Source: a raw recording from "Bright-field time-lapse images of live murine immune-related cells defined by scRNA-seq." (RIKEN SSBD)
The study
The depositors filmed single live mouse cells, then isolated each with an automated cell picker and profiled it by single-cell RNA sequencing, which gave the cell its type. One set covers three cell lines (T cell, leukemia, hematopoietic progenitor); another covers primary blood CD4+ T, CD8+ T and B cells.

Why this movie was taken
It is one of many recordings in a collection pairing label-free movies with sequencing-defined cell types, and was not chosen for any event. It shows one cell typed as leukemia line, apparently imaged in a mixture of the three lines (inferred from the file name). Greyscale bright field, Nikon Ti2-E, 20x objective, one focal plane; brightness is optical contrast and depends on focus, not a reporter. 30 frames, 1 min apart, 0 to 29 min. The field is 32 x 32 µm, enlarged 4x from 100 x 100 px (0.08 µm per pixel as shown), with fixed contrast and no averaging. The crop appears re-centred on the cell in each frame, so travel across the dish cannot be read. No treatment or stimulus is recorded; medium, temperature and substrate are unknown.

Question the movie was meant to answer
What do the shape, outline and internal texture of this cell look like over 29 min, and do they change?

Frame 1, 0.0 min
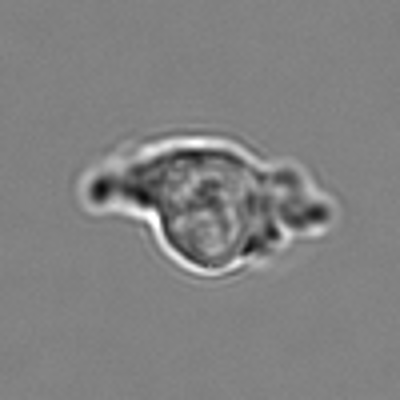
This is a single mouse leukemia-line cell, identified by sequencing after filming. Its membrane is backed by a contractile actin-myosin cortex that normally pulls a suspended blood cell toward a sphere. Where actin polymerises against the membrane, or where the cortex weakens and pressure pushes the membrane out, the cell makes protrusions or blebs. Microtubules and adhesions, if it has any, help hold an elongated shape.

The cell is now far from round, so its cortex is organised unevenly. A body about 8 to 10 µm across carries extensions at opposite ends, giving a total span near 20 µm. One end is a tapering arm with a knob at its tip; the other is broader and lobed, with several small projections. This resembles a polarised, motile leukocyte with a leading edge and a uropod, but one frame cannot say which end leads, and blebbing or early damage could also produce knobs. The smooth, continuous edge of the body suggests an intact membrane. The mottled interior probably combines nucleus, which fills much of such cells, with organelles; the rounded pale area could be a nuclear lobe or a vacuole.

With no stimulus recorded, the movie tests whether this shape is stable or continually remodelled over minutes.

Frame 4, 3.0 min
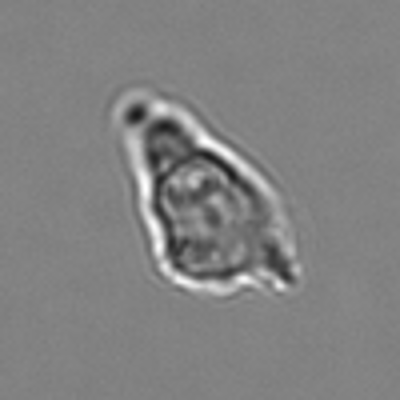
The cell is crawling fast while it rebuilds its outline within a minute or so. Measured against the stationary background texture, its centre moves about 20, 15 and then 13 µm in successive minutes, always toward the end that was lobed at the start and away from the narrow end. Travel along the cell's own axis favours active migration over drift with the medium, and makes early damage unlikely.

The front is reshaped repeatedly: the lobed end smooths into a broad, rounded end by 1 min, and a short pointed projection has appeared there by 3 min. The trailing end is a narrow, ragged tail at 2 min, then a wider taper with a knob just beyond it. It is therefore probably a uropod-like rear. Migrating T cells elsewhere advance by extending a lamellipodium and retracting a uropod (PMC2808253); local actin assembly or blebbing balanced by myosin contraction could do the same here. The long axis also swings by roughly 40°.

At 3 min a curved boundary separates the taper from the rounded main body; it could be the nuclear edge or a cortical constriction. The pale area seen at the start has no clear counterpart now, though focus shifts also alter the internal texture.

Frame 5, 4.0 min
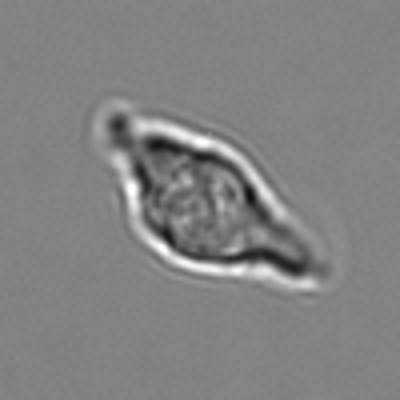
The cell has drawn itself into a spindle and moved about 11 µm in the minute, toward the end with the new arm, so that end leads and the knob end trails. The small spike of 3 min is now a smooth, broad-based arm, and the span grows from about 18 to 20 µm because the front advances slightly more than the rear. A tapered arm with a gently concave flank fits actin-driven extension, or a tip pulled taut by an adhesion, better than a round, pressure-driven bleb, though one minute between frames could hide a bleb that was later reshaped.

At the rear, the knob persists and now joins the body through a short neck. It has travelled with the cell, so it is probably the cell's own tail tip rather than debris. The curved boundary beside it has gone and the taper has merged with the body. That favours a passing cortical constriction that relaxed, although nuclear movement or a focus change could also erase it.

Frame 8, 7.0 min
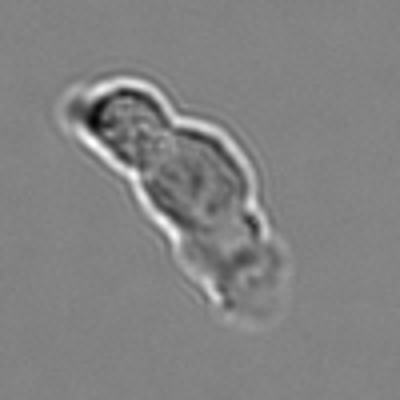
The cell keeps a front and a rear but loses ground. It advances about 18 µm by 5 min and 10 µm more by 6 min toward the end opposite the knob, then by 7 min the whole cell, knob included, slips back about 13 µm. Because both ends move back together, this is more than tail or front remodelling; weak attachment with elastic recoil is one guess, and a push from the medium another.

The front changes shape each minute. The tapered arm opens by 5 min into a faint web between two prongs, collapses to a sharp point by 6 min, and re-expands by 7 min into a faint, uneven sheet 6 to 7 µm long. Its low contrast and internal folds suggest a thin, ruffling lamella built by branched actin, although part may simply lie out of focus. The axis swings by about 30°, and the span reaches about 23 to 24 µm.

Behind the sheet, a waist separates a smoother oval, probably the nucleus, from a granular lobe probably packed with organelles. Polarised T cells elsewhere gather endo-lysosomes at the uropod (PMC13503823). The waist is visible at 5 min, weak at 6 and deep at 7, which fits actomyosin constriction.

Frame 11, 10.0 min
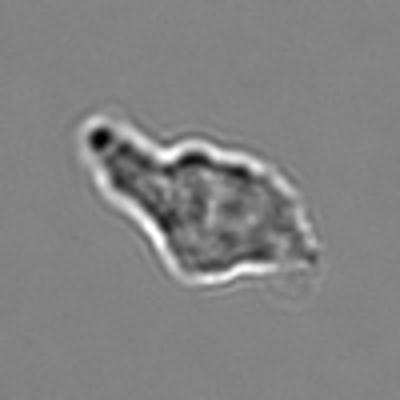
The cell stalls and reorganises before setting off again. It shifts about 5 µm, mostly sideways, by 8 min, stays in place at 9 min, and advances about 8 µm toward the sheet-bearing end by 10 min.

Its rear empties mostly before it advances. The waist is sharp at 8 min and closer to the knob (about 7 to 5 µm) as the lobe behind it shrinks. By 9 min the waist is gone, and by 10 min the rear is a slender taper ending in a compact, dark knob. Rear actomyosin contraction probably pushes cytoplasm toward the front, which fits a uropod-like rear.

The front alternates over minutes: the sheet of 7 min is withdrawn or folded at 8, a thin, smooth-rimmed lobe appears at 9, just before the advance, and only a faint rounded film remains at one corner by 10. Meanwhile the body broadens to about 11 µm with angular corners. This fits cycles of lamella growth and collapse, but the rounded film could be a bleb or lie out of focus.

The nucleus-like oval and granular rear are no longer distinct, so the earlier organelle arrangement is less certain.

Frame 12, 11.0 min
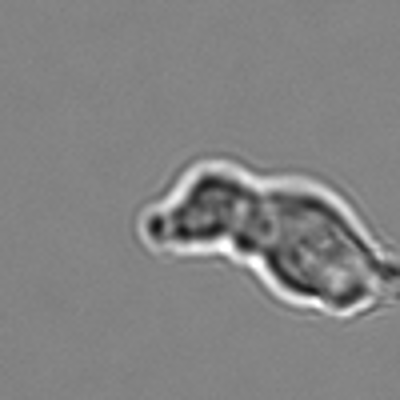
The cell runs forward about 20 µm in a minute, one of its fastest steps, while pinching in at the middle and redistributing its contents into two lobes. Rear and front advance almost equally, so the whole cell is carried forward with the knob still trailing.

A new waist lies about 7 µm from the knob, and the slender taper of 10 min has become a rounded rear lobe, so the rear emptying of 8 to 10 min was not a one-way flow. Meanwhile the main body narrows from about 11 µm to 8 or 9 µm and loses most of its angular corners. A band of cortical actomyosin tightening across the body would squeeze cytoplasm both ways and explain all three changes. The small ring beside the waist could be a vesicle or a nuclear fold.

The knob persists behind its short neck, which supports a tail tip. At the leading end, a narrow dark process with faint material beside it runs out of the crop, so the cell spans at least 20 µm. Its position makes a new front extension likely, though contact with a neighbouring cell cannot be excluded.

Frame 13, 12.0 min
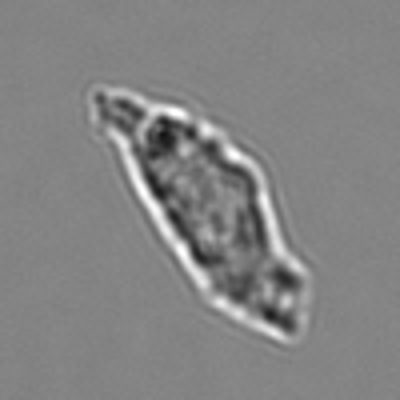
The cell has released its waist and stretched out while advancing about 15 µm, so the pinch of 11 min was a constriction that relaxed within a minute and not a step toward splitting. The front moves farther than the rear, and the two lobes become one continuous body about 7 to 8 µm wide, spanning about 26 µm, its longest fully visible extent so far. The long, nearly straight flank suggests a cortex under tension, probably pulled between a protruding front and a lagging rear, though no adhesion can be seen.

The front is now a broad, squared-off end with two dark corners, as a spreading or ruffling lamella might look. No neighbour touches it, which favours the process of 11 min having been the cell's own extension.

The former knob end still trails. It is now a blunt, textured process about 4 µm long, without the round knob and short neck, so the tail tip is remodelled too while the cell's polarity holds.

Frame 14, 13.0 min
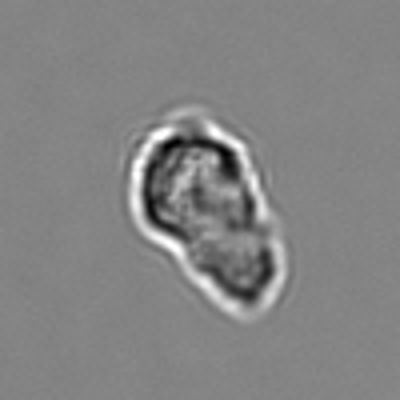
The cell pulls its rear up behind a front that keeps advancing, so the stretch of 12 min ends by tail retraction. The rear moves forward about 14 µm in the minute and the front about 6 µm; the span falls from about 26 to 17 µm while the main lobe widens to about 10 µm. Release of the lagging tail followed by actomyosin contraction would explain this, and would push cytoplasm into a shorter, rounder cell. The thicker, high-contrast rim suggests a taller body, though focus may contribute.

The contraction is uneven: a shallow waist, deeper on one flank, sets off a smaller lobe about 7 µm wide. This smaller lobe lies at the leading end and the larger one at the rear, so most of the cell's bulk now sits behind the waist.

A faint, low cap bulges beyond the larger lobe, where the bright rim is interrupted. As it lies at the rear, it is probably a remnant of the withdrawn tail, though a small bleb could look similar.

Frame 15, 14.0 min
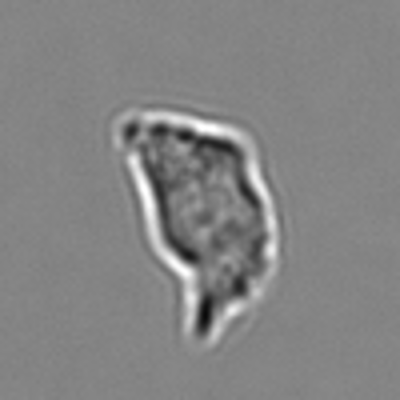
The cell sets off again, moving about 16 µm in a minute in the same direction, so the contraction at 13 min belonged to its crawling rather than to lasting detachment or death. Front and rear both advance, by about 17 and 15 µm, so the span recovers only from about 17 to 19 µm. The two lobes merge into one angular body about 9 µm wide as the waist relaxes.

The leading end now bears a narrow process about 4 to 5 µm long, set off to one flank. Its thin, tapered form fits bundled actin or a membrane tip held by an adhesion better than a round bleb, and its place at the front makes a newly formed tail unlikely.

At the rear, the low cap is gone and the cortex is drawn into a straight edge ending in a beaded corner, perhaps folded tail membrane. The earlier cap was therefore short-lived. The interior looks more even, suggesting a flatter body or mixed contents, though focus may contribute.

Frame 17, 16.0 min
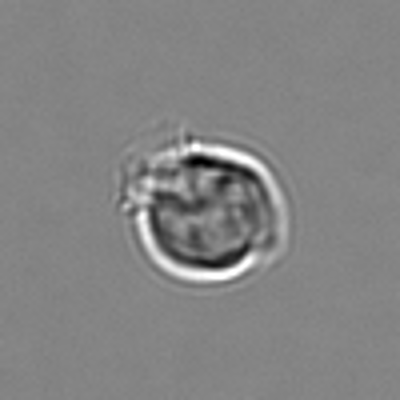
The cell stops crawling and becomes nearly round, its most complete contraction so far. It creeps about 4 µm by 15 min and about 1 µm by 16 min, after running 16 µm in the minute before. The front hardly moves while the rear comes up about 6 µm, so the narrow process was probably absorbed as the body filled its place. The span drops from about 19 to 14 µm, a one-sided notch separates a smaller front lobe, and a small knob remains at the rear. By 16 min the notch has relaxed and the main body is about 10 to 11 µm across. Cortical actomyosin tension without a protruding front could explain both the rounding and the halt, although tilting could also shorten the outline.

The cortex is still uneven. One side, toward the former rear, carries a ragged fringe of thin folds and a fine spike reaching 2 to 3 µm outward, probably collapsed tail membrane or actin ruffles; small blebs could look similar. Rounding before mitosis or death cannot be excluded. The dark, bent line inside may be a nuclear cleft or a surface fold.

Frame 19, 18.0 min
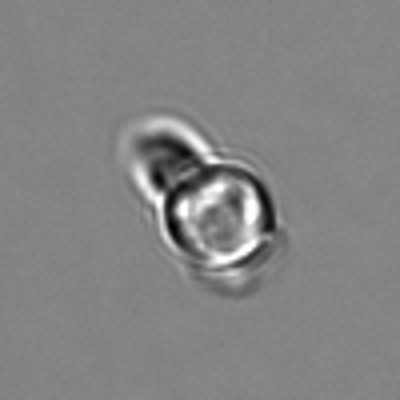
The cell breaks out of its rounded state and pinches into two parts while moving only slowly, about 5 µm and then 4 µm, and in differing directions. It is probably searching for a new front, and lasting rounding for mitosis or death is less likely. At 17 min it is polarised again, about 18 µm long, with a smooth, blunt end and an opposite end drawn into a ragged, forked taper. The taper reaches onto new ground in the direction the cell has moved, so it is more likely a folded protrusion than a trailing tail.

By 18 min the taper is gone. A sharp neck separates a nearly spherical body about 9 µm across from a smooth lobe about 6 µm wide. The lobe stands where the blunt end was, while the sphere lies mostly to one side of the former body. A cortical actomyosin ring probably pinched off the remaining end as the main contents shifted sideways. The sphere's rim contrast is partly reversed while the lobe's is not, so the two parts probably lie at different heights, as if the body had lifted or tilted.

Beyond the sphere, a faint cap spreads 2 to 3 µm; it may be a thin lamella, a bleb or membrane out of focus. Which end will lead is still unclear.

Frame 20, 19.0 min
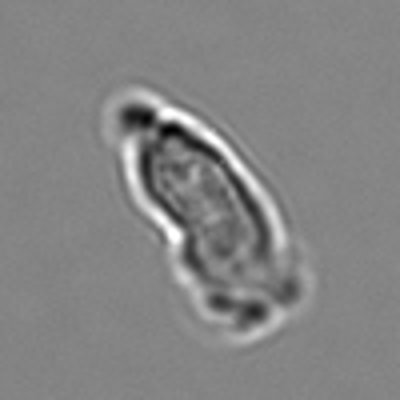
The cell resumes crawling, moving about 13 µm toward the side where the sphere and faint cap lay, so that end is the front. It releases most of its neck and stretches again, which makes the deep pinch of 18 min a transient constriction rather than a step toward splitting. Sphere and lobe become one continuous body about 7 to 8 µm wide, and the front advances farther than the rear, so the span grows from about 17 to 20 µm. Granular texture now runs throughout, which makes a simple bleb less likely. A notch remains on one flank, about 10 µm from the rear end. It could be the old neck carried forward with the cell, which would mean that cytoplasm refilled the rear part, or a new constriction. The normal rim contrast returns along both flanks, as if the body had settled back into one plane.

At the front, the cell now has a broad, rounded margin with several dark spots, probably a ruffling lamella that grew from the capped side, although clustered blebs could look similar. A compact knob about 3 µm wide trails at the opposite end. This restores the front-and-tail layout seen before the cell rounded up.

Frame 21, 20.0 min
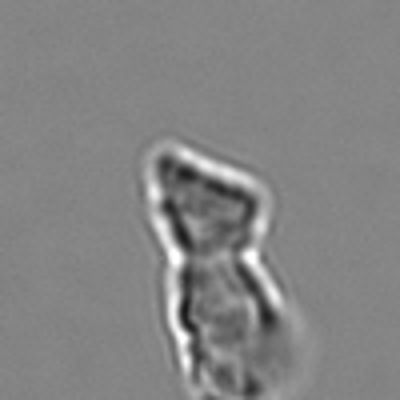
The cell advances about 9 µm or more toward its spreading end while tightening its waist again, so that end is a working front. The notch left at 19 min now cuts into both flanks, leaving a neck about 5 to 6 µm wide, probably under a renewed band of cortical actomyosin. If this is the same site and the axis turned only about 20 to 25°, the neck was carried forward with the cell rather than staying fixed to the dish. The knob-side part has shortened from about 12 to 9 µm, while the front part has grown from about 10 to at least 12 µm. Cytoplasm probably passed through the neck toward the front, but that end runs out of the crop.

There, a smooth, faint film about 7 µm long bulges from one flank. Its low contrast favours a thin lamella growing from the ruffled margin, though a broad bleb or poor focus could look similar. The knob has become an angular corner on a straight edge about 7 µm long, so the tail tip was reshaped as the rear moved up.

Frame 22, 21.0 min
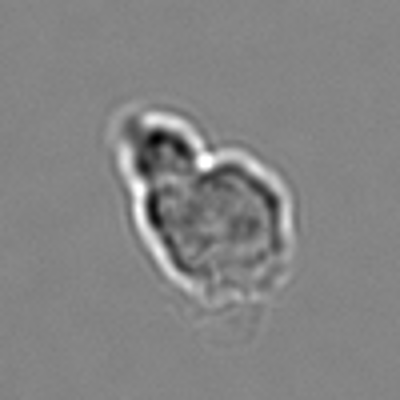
The cell slips backward about 7 µm or more as it shortens, so the tightening of 20 min did not drive a forward step. The knob-side end moves back about 5 µm, away from the spreading end. The front lost at least 8 µm, as its farthest reach at 20 min lay outside the crop. Both ends retreating together suggests weak attachment, with recoil or a push from the medium as possible causes.

If the axis turned only about 25°, the part behind the neck shrinks from about 9 to 6 µm long and becomes a rounded lobe, while the other part broadens from about 7 or 8 to 10 µm. The neck remains about 5 µm wide and has itself moved back, so contents may have passed into the larger part even as the cell lost ground; a lobe that merely retracted or tilted could look similar.

At the broad end, the flank film of 20 min has gone or been reshaped. The margin is now ragged with small folds, and a faint film reaches about 4 µm beyond it, best explained as a thin, ruffling lamella, although an out-of-focus bleb remains possible. The dense, mottled main body probably holds the nucleus, but no nuclear edge is clear enough to show whether it moved through the neck.

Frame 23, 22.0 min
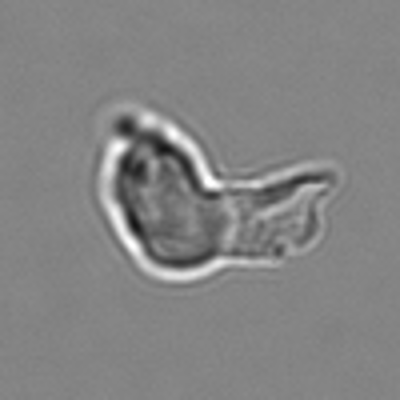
The cell slides back about 3 µm more but throws out a new protrusion to one side, so it is probing a new direction rather than advancing. The faint film of 21 min is replaced by a thin, textured sheet about 8 to 9 µm long and 6 to 7 µm wide. It points some 60° away from the film's direction, while the thick body keeps nearly the same long axis, which favours a steered or new protrusion over whole-cell rotation. The sheet's flat interior, internal ridge and pointed corner fit a lamella with folded, ruffling actin better than a bleb.

The body is now a smooth oval with a pale boundary at the sheet's base, probably where thick, nucleus-containing cytoplasm gives way to the lamella. The neck has relaxed along one flank. The sharp bend on the other could be its remnant or a new body-sheet junction. If it is the remnant, contents have returned rearward, so the emptying inferred at 21 min was not sustained. A small dark knob again marks the end opposite the sheet.

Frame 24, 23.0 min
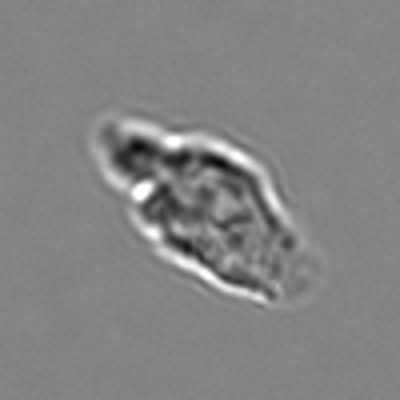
The cell realigns its thick body with the sheet and stops slipping back; its centre moves only about 1.5 µm, so this is reorganisation before an advance rather than an advance. The body axis swings about 25° toward the 22 min sheet, and the bend and the pale boundary at the sheet's base are gone. The thick, granular part now reaches about 18 to 19 µm and covers most of the ground the sheet held, so cytoplasm probably flowed into the sheet, although the sheet could have retracted while the body stretched. At this broad end, a faint, rounded film extends 3 to 4 µm, probably a new lamella, though a thin bleb is possible.

The opposite end is pinched into a dark lobe about 5 µm wide by a deep notch on one flank and a shallow one on the other. Local actomyosin constriction could squeeze contents forward from here. The former bend has smoothed out, which favours a body-sheet junction over a lasting neck, so the rearward return raised at 22 min is now less likely. The coarser interior could reflect flattening, mixing or focus.

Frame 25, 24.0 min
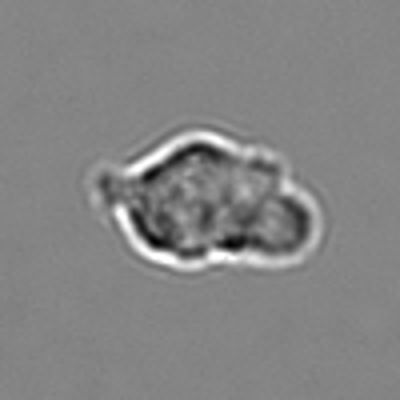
The cell starts forward again, about 4 µm in the minute, by drawing up its rear while the front swells into a blunt lobe. The rear advances about 5 µm and the front 3 to 4 µm. If the axis turned only about 30°, the dark, pinched lobe of 23 min has shrunk from about 5 µm to a faint knob about 3 µm across. The total span falls from about 21 to 18 or 19 µm while the main body widens to 10 or 11 µm. Contraction of rear actomyosin probably pushed cytoplasm into the body, although simple retraction or tilting could look similar.

At the leading end, the faint film is replaced by a smooth, rounded lobe about 6 µm wide, set off by a notch on one flank. Its even interior and strong rim suggest a thick, pressure-filled protrusion with few organelles, making a bleb more plausible than the new lamella favoured at 23 min, though a filled lamella remains possible. A low, ragged ledge beside it may be leftover ruffle. The cell may therefore mix bleb-like and sheet-like protrusions.

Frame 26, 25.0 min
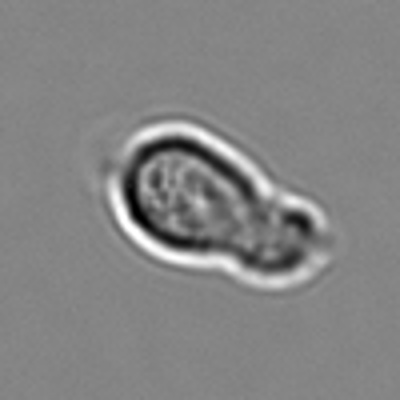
The cell moves about 10 µm in the direction of its front lobe, rounding up its rear body and filling that lobe as it goes. Rear and front advance almost equally, so it settles into a pear shape with little change in overall length (about 19 µm). If the axis turned only about 15 to 20°, the smooth lobe of 24 min has widened from about 6 to 7 µm or slightly more, and the ledge and notch beside it have merged into its outline. Granular texture now runs through a waist about 7 µm wide into the lobe, so cytoplasm and organelles probably followed the protrusion. That makes an empty, short-lived bleb less likely, although a bleb that refilled remains possible.

The rear body has a smooth, thick, high-contrast rim, as a taller body under even cortical tension would, though focus may contribute. The knob is reduced to a dark speck within a faint film beyond the trailing end, so this is probably withdrawn tail membrane. A small faint tip interrupts the front lobe's rim. The layout recalls the pinch of 18 min, but with a shallower waist.

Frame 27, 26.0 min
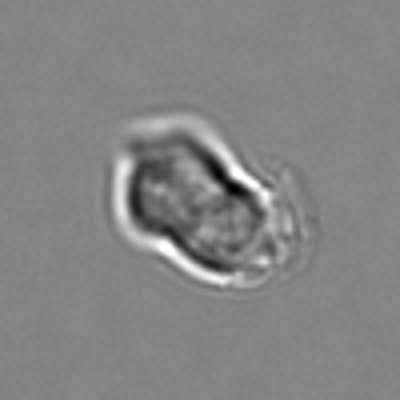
The cell advances about 3 µm and appears to pass its contents forward through its waist while spreading a thin, folded front. The long axis turns by only about 15°, so the ends can be matched. The rear comes up about 5 µm and the front gains about 2 µm. The part behind the waist shortens from about 12 to 7 µm, while the part ahead grows from about 7 to nearly 10 µm, including its thin margin. The waist itself moves no more than about 2 µm relative to the background, so it sits farther back along the cell. A band of cortical actomyosin probably stayed nearly in place as cytoplasm went through, although one constriction could have relaxed as another formed.

The front lobe's thick rim gives way to a fan of fine folds 3 to 4 µm wide, probably a ruffling lamella, so the bleb suggested at 24 min was at most short-lived. The rear is now angular and its rim blurred, perhaps because it is lifted out of focus.

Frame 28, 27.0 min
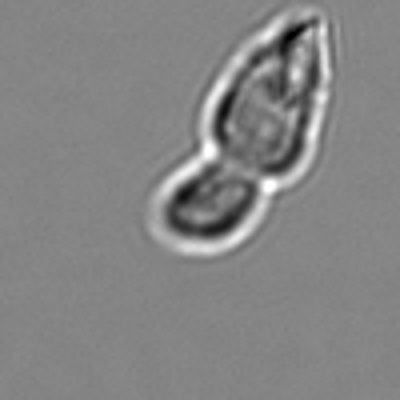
The cell makes a sharp turn: its centre moves about 10 µm at more than 90° to its previous heading, and the waist tightens as it goes. The long axis swings by about 90° in a minute, while the waist narrows from about 8 to 5.5 µm and the span grows from about 17 to 21 µm. Stronger cortical actomyosin contraction probably pushes contents into both parts. Earlier pinches relaxed, so this one need not mean division.

The smooth lobe, near 7 µm, lies over ground held by the rear of the cell at 26 min, while the larger part reaches onto new ground to one side and the old, folded front has left its place. The lobe is therefore most likely the former rear. The larger part, about 14 µm long, tapers to a point with dark ridges and is probably the new front, either the ruffled margin swung round and drawn out or a fresh extension that replaced it. One minute between frames leaves that choice open.

A pale-edged oval in the larger part is probably the nucleus, lying beside the neck rather than in it.

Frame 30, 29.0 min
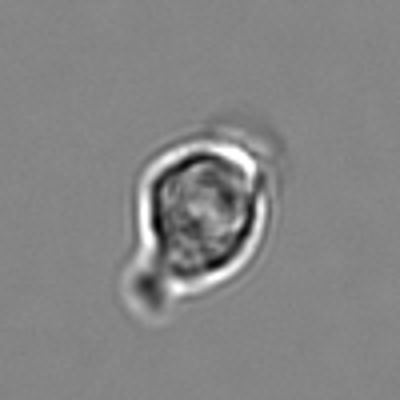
The cell completes its turn by advancing in the new direction and bringing up its rear, so the 27 min neck too did not lead to division. It moves only about 2 µm by 28 min, then about 10 µm toward the pointed end by 29 min. The axis turns only about 10° per minute, allowing the ends to be matched. The trailing 7 µm lobe becomes a process about 4 µm wide by 28 min and a dark knob about 3 µm across by 29 min. Rear actomyosin probably squeezed its contents into the main body, though retraction or tilting could look similar.

The pointed, folded end persists at 28 min and is gone at 29 min, when the rear has advanced about 12 µm and the front about 6 µm. The body has moved over and past the point's position, so the point was probably absorbed by the advancing front, and the span falls from about 23 to 17 µm mainly because the rear caught up. A faint film 2 to 3 µm wide lies ahead of it now, perhaps a new lamella, a bleb or out-of-focus membrane.

Over 29 min the cell never settles into one shape, yet keeps a continuous outline without visible lysis or division. It ends about 160 µm from its start. Travel mostly along its own axis, with a trailing knob and turns led by new protrusions, is what active crawling would produce, though passive drift is not fully excluded.

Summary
This leukemia-line cell behaves like a crawling leukocyte: its ends extend and withdraw, its cortex contracts and relaxes, and it covers ground. Measured against the stationary background texture, it ends about 160 µm from its start after a path of about 260 µm, averaging roughly 9 µm per minute. Actin assembly probably drives the thin sheets and actomyosin the waists and rounding, though neither was labelled. From 0 to 6 min it runs 10–20 µm per minute with a compact knob or tail trailing. It slips back about 13 µm at 7 min, pauses, then runs again from 10 to 14 min with the same polarity, pinching at 11, stretching to about 26 µm at 12 and drawing up its rear at 13. It halts and is nearly round at 16. At 18 min a sharp neck separates a sphere from a lobe; by 19 min the cell is one body moving off toward the sphere's side. It slides back about 10 µm between 20 and 22 min while a new sheet forms to one side, then advances until 26. At 27 min it turns sharply, and by 29 min it has moved on toward the new pointed end, with the rear lobe reduced to a knob. No pinch became division, and no lysis was seen.

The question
The movie answers clearly for shape and outline, and partly for internal texture. The cell is usually elongated and irregular, with a continuous outline that changes within a minute: processes at both ends at 0 min, two lobes at 11, sphere plus lobe at 18, a tapered body with a faint film at 23, and a compact body with a knob at 29. Much of this change belongs to locomotion, as the span grows when the front outruns the rear and falls when the rear catches up (12–13, 28–29 min). The interior stays mottled or granular, but its pattern changes, and ovals suggesting a nucleus appear only briefly (7 and 27 min). One focal plane cannot separate real rearrangement from tilting or focus, most obviously at 18 min. One-minute sampling leaves some details open, such as whether the front swung or was replaced at 27 min.

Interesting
1. The cell repeatedly forms a waist that relaxes (7–8, 11, 18, 20–21, 25–27 min), often as one lobe shrinks and the other grows. From 25 to 26 min the waist shifts no more than about 2 µm while the rear comes up about 5 µm, as if contents passed through it; at 21 min a waist instead moves back with the whole cell. The pinching is certain; flow is moderately likely. Image myosin and tracked organelles in 3D, then inhibit myosin II or ROCK.

2. The cell probably mixes protrusion types: folded sheets (7, 22, 26 min) and a smooth lobe that later gains granules (24–25 min). It could switch between actin-driven and pressure-driven extension. Confidence is moderate for sheets, low for blebs. Image actin and membrane every few seconds, with Arp2/3 or myosin inhibition.

3. The cell alternates runs with backward slips of the whole body (7 and 21–22 min), and at 18 min the sphere's rim contrast partly reverses. It may be held only weakly, so that it can lift, recoil or be pushed by the medium. The slips are well measured; their cause is a guess, and focus alone could explain the rim. Z-stacks with interference reflection microscopy, in uncropped fields with neighbouring cells as drift markers, would test attachment.

